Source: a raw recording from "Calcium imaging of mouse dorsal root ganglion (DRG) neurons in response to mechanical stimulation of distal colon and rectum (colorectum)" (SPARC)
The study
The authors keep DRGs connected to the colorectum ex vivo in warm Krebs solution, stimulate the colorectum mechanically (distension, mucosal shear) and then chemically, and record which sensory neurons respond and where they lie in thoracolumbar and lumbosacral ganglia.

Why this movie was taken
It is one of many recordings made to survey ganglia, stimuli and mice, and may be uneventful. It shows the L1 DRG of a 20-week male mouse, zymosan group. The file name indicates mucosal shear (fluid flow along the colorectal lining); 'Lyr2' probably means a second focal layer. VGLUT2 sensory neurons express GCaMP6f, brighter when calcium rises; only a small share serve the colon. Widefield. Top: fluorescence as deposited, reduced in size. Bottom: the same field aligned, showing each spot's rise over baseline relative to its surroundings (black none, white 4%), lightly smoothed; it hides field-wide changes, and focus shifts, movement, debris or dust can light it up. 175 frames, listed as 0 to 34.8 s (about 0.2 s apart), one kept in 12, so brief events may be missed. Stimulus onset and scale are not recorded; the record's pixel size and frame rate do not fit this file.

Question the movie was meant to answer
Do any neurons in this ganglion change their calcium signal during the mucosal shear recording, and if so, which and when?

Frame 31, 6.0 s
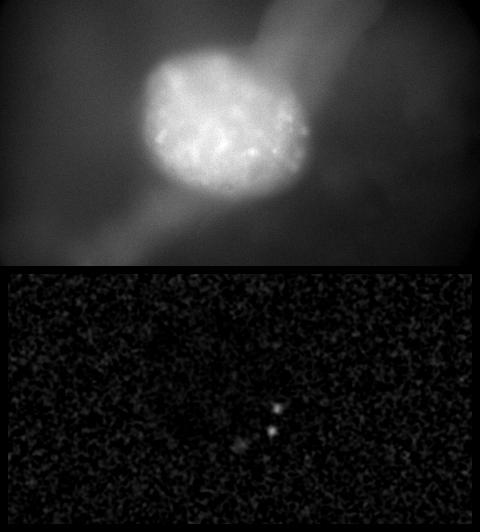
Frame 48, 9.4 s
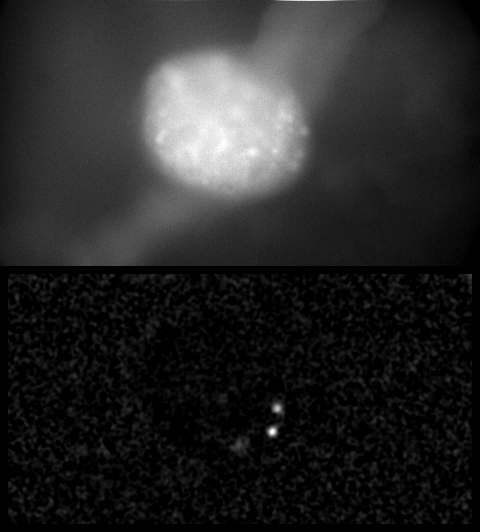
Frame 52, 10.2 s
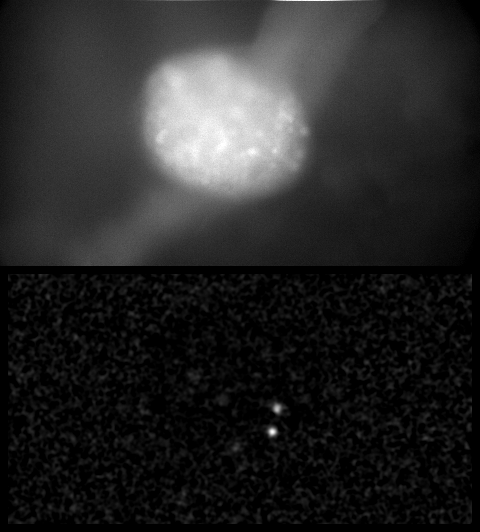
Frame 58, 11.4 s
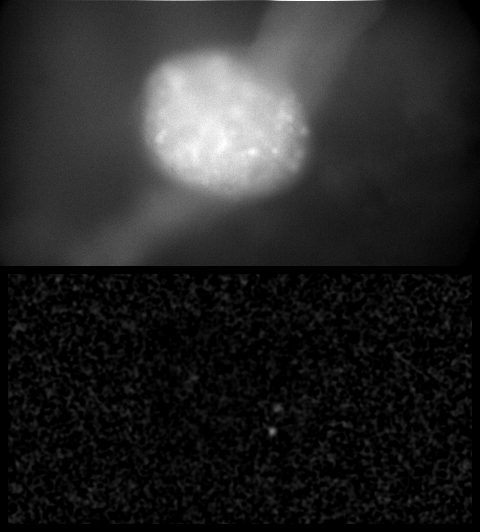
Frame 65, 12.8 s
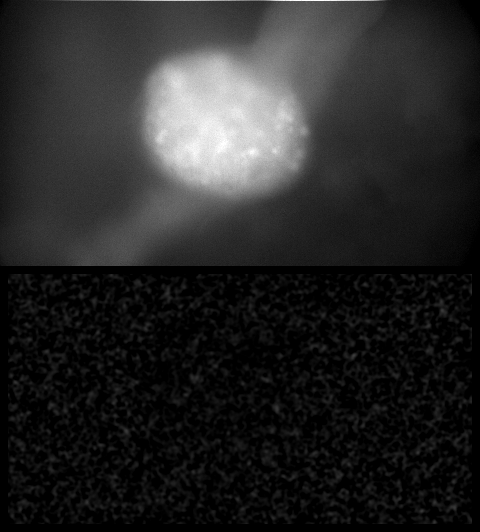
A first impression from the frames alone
Two separated neurons repeatedly load and clear calcium together. Frames: both cells rise at 5.0 to 5.2 s, dip together, plateau near 9.4 to 10.2 s and pass half-decay within about 0.2 s of each other. After 17 to 20 s near baseline they rise together again from 34.0 s, while brighter neighbours stay flat. The notes place their centres about three apparent soma widths apart and report the same two sites co-active in three companion recordings of shear and distension. Knowledge: spikes invading DRG somata raise calcium, and inflammation can increase coupling between DRG neurons or through satellite glia. Inference: a stable functional pair, either sharing a receptive field or coupled across an intervening gap. Two cells of one pair cannot separate these, and shear is not shown to be the drive.

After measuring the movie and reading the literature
Two separated sensory spots always fire together
In one mouse sensory ganglion, two cell-sized spots about three cell widths apart brightened and dimmed together in all six bouts seen across four recordings, and what ties them together (a shared input, coupling, or belonging to one cell) is untested.

The tests that would decide cause (coupling block, cutting the colonic nerve, full-rate timing, a vehicle-treated ganglion) could not be run. What can be counted is the pairing: 6 of 6 bouts, in 4 of 4 recordings of one ganglion from one mouse, involve both spots. Two bouts are cut by a recording's end.

In the main movie both rise from about 5 s, dip near 7.6 s, peak near 9-10 s, fall through half-maximum within 0.14 s of each other, and rise again at 34.0 s. The processed traces correlate at 0.987, against a shifted maximum of 0.36. Projection or processing did not create this: the raw panel gives 0.92, and with the slow envelope removed the raw traces still agree inside bouts at 0.94 and 0.93 in the two Lyr2 movies, 0.68 and 0.75 in the dimmer Lyr1 movies. Keeping one frame in 12 limits lag to about 0.2 s and could hide brief solo events.

Are they two cells? They are two compact images of different width with nothing rising between them, and not an optical ghost: 6 of 6 other active sites lack a comparable partner at that offset. But neither sits on a bright resting soma, and a difference in decay that I first used as evidence for two cells is absent in the raw main movie. A soma with a coil of its own axon therefore stays possible, at about 17%.

Is the gut stimulus the drive? Small jolts of the ganglion recur at similar times within each stimulus type and probably mark valves (inference). The pair starts with the first jolt here but about 8 s after it in the other shear movie, and is silent through the main displacement of one distension run. The second bout here follows the later jolt by 7 s, so a variable delay is not excluded. Displacement tracked the pair in 1 of 24 comparisons.

I favour shared peripheral drive of two afferents, about even odds. Coupling in the ganglion is permitted but untested. Colonic inflammation raises satellite-glial coupling; uninflamed young-adult neurons were uncoupled in one study.

No pair timing appears in the passages read of the source paper; its figures were unavailable. The nearest opened result is DRG synchrony within hours of nerve injury (PMC9908980). What is left as new is narrow: one stable, selective, separated pair in a colon-attached ganglion. Two movies of other mice showed none, but are weak controls. The full 2100-frame file would test order and solo events.

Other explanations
1. Two parts of one neuron, such as soma plus coiled axon, or light from one source: about 17%, raised because the tail difference failed in the raw main movie and raw modulation is almost identical. Against: two compact spots of different width, nothing rising between them. A simple optical ghost is excluded by 6 of 6 other sites.
2. Coupling in the ganglion (electrical, satellite-glial, chemical): about 16%. For: tight, stable pairing in a zymosan mouse. Against: a gap of about three spot widths with no recruited cell seen; no blocker, no vehicle comparison, no measurable conduction order at 0.2 s.
3. Common drive or cross-excitation at a cut or damaged branch: about 13%. For: timing does not consistently follow the jolts; dissection cuts axons; synchrony within hours of axotomy is published (PMC9908980). Against: only two cells; the main bout begins with a jolt.
4. Movement, focus or processing artefact: about 2%. Raw panel agrees, no rings, jolts elsewhere do not light the pair.
5. Chance coincidence: about 2%; 6 of 6 bouts shared.

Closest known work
Nearest opened: PMC9908980 (passages). DRG neurons in awake mice become more correlated within 3 hours of nerve injury, initiated by axotomised cells and ATP at the injury. Same: synchronised DRG calcium activity. Differs: in vivo, L4, population measure, nerve injury. Left as new here: one stable, selective, separated pair in an ex vivo L1 ganglion still attached to the colorectum, in 4 recordings of one mouse.
PMC12140901 (passages): clustered firing of adjacent DRG neurons after nerve injury, tied to vessel movement; pokes evoked clusters in 6 of 7 injured and 0 of 8 normal DRGs ex vivo (average 10.5 neurons). Differs: large adjacent clusters.
PMC4602093 (review passages): colonic inflammation raises satellite-glial gap-junction coupling. Differs: dye coupling and excitability, no paired firing.
PMC9916822 (passages): 0 of 148 filled neurons coupled at 3 months, 3-23% coupled to neighbours' glia in aged mice. Weakens default coupling at about 4.6 months; not an inflamed group.
PMC6513768 (passages): colorectal afferent classes and location.
PMC5017920 (Kim 2016) and PMC8776619 (Zheng 2022): tried, not in the open collection, so not compared.

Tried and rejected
- Different decay tails as proof of two cells: dropped. Clear in the processed panel, absent in raw main, modest in raw Lyr2 distension. The processed panel's subtraction and zero-clipping may have made it.
- Optical ghost: rejected, 6 of 6 other sites lack a partner.
- Fit of calcium decay times: hit the search limit of 0.3 s, uninformative.
- Pair activity as a readout of displacement, spots masked: 1 of 24 comparisons above null p95.
- A 30 s rhythm: only two intervals, not claimed.
- High correlations in 20200826: shifting bands of tissue or focus, not cells.
- In Lyr1 movies the unsmoothed raw whole-trace r is only 0.25 and 0.29; the lightly smoothed within-bout r is 0.68 and 0.75.

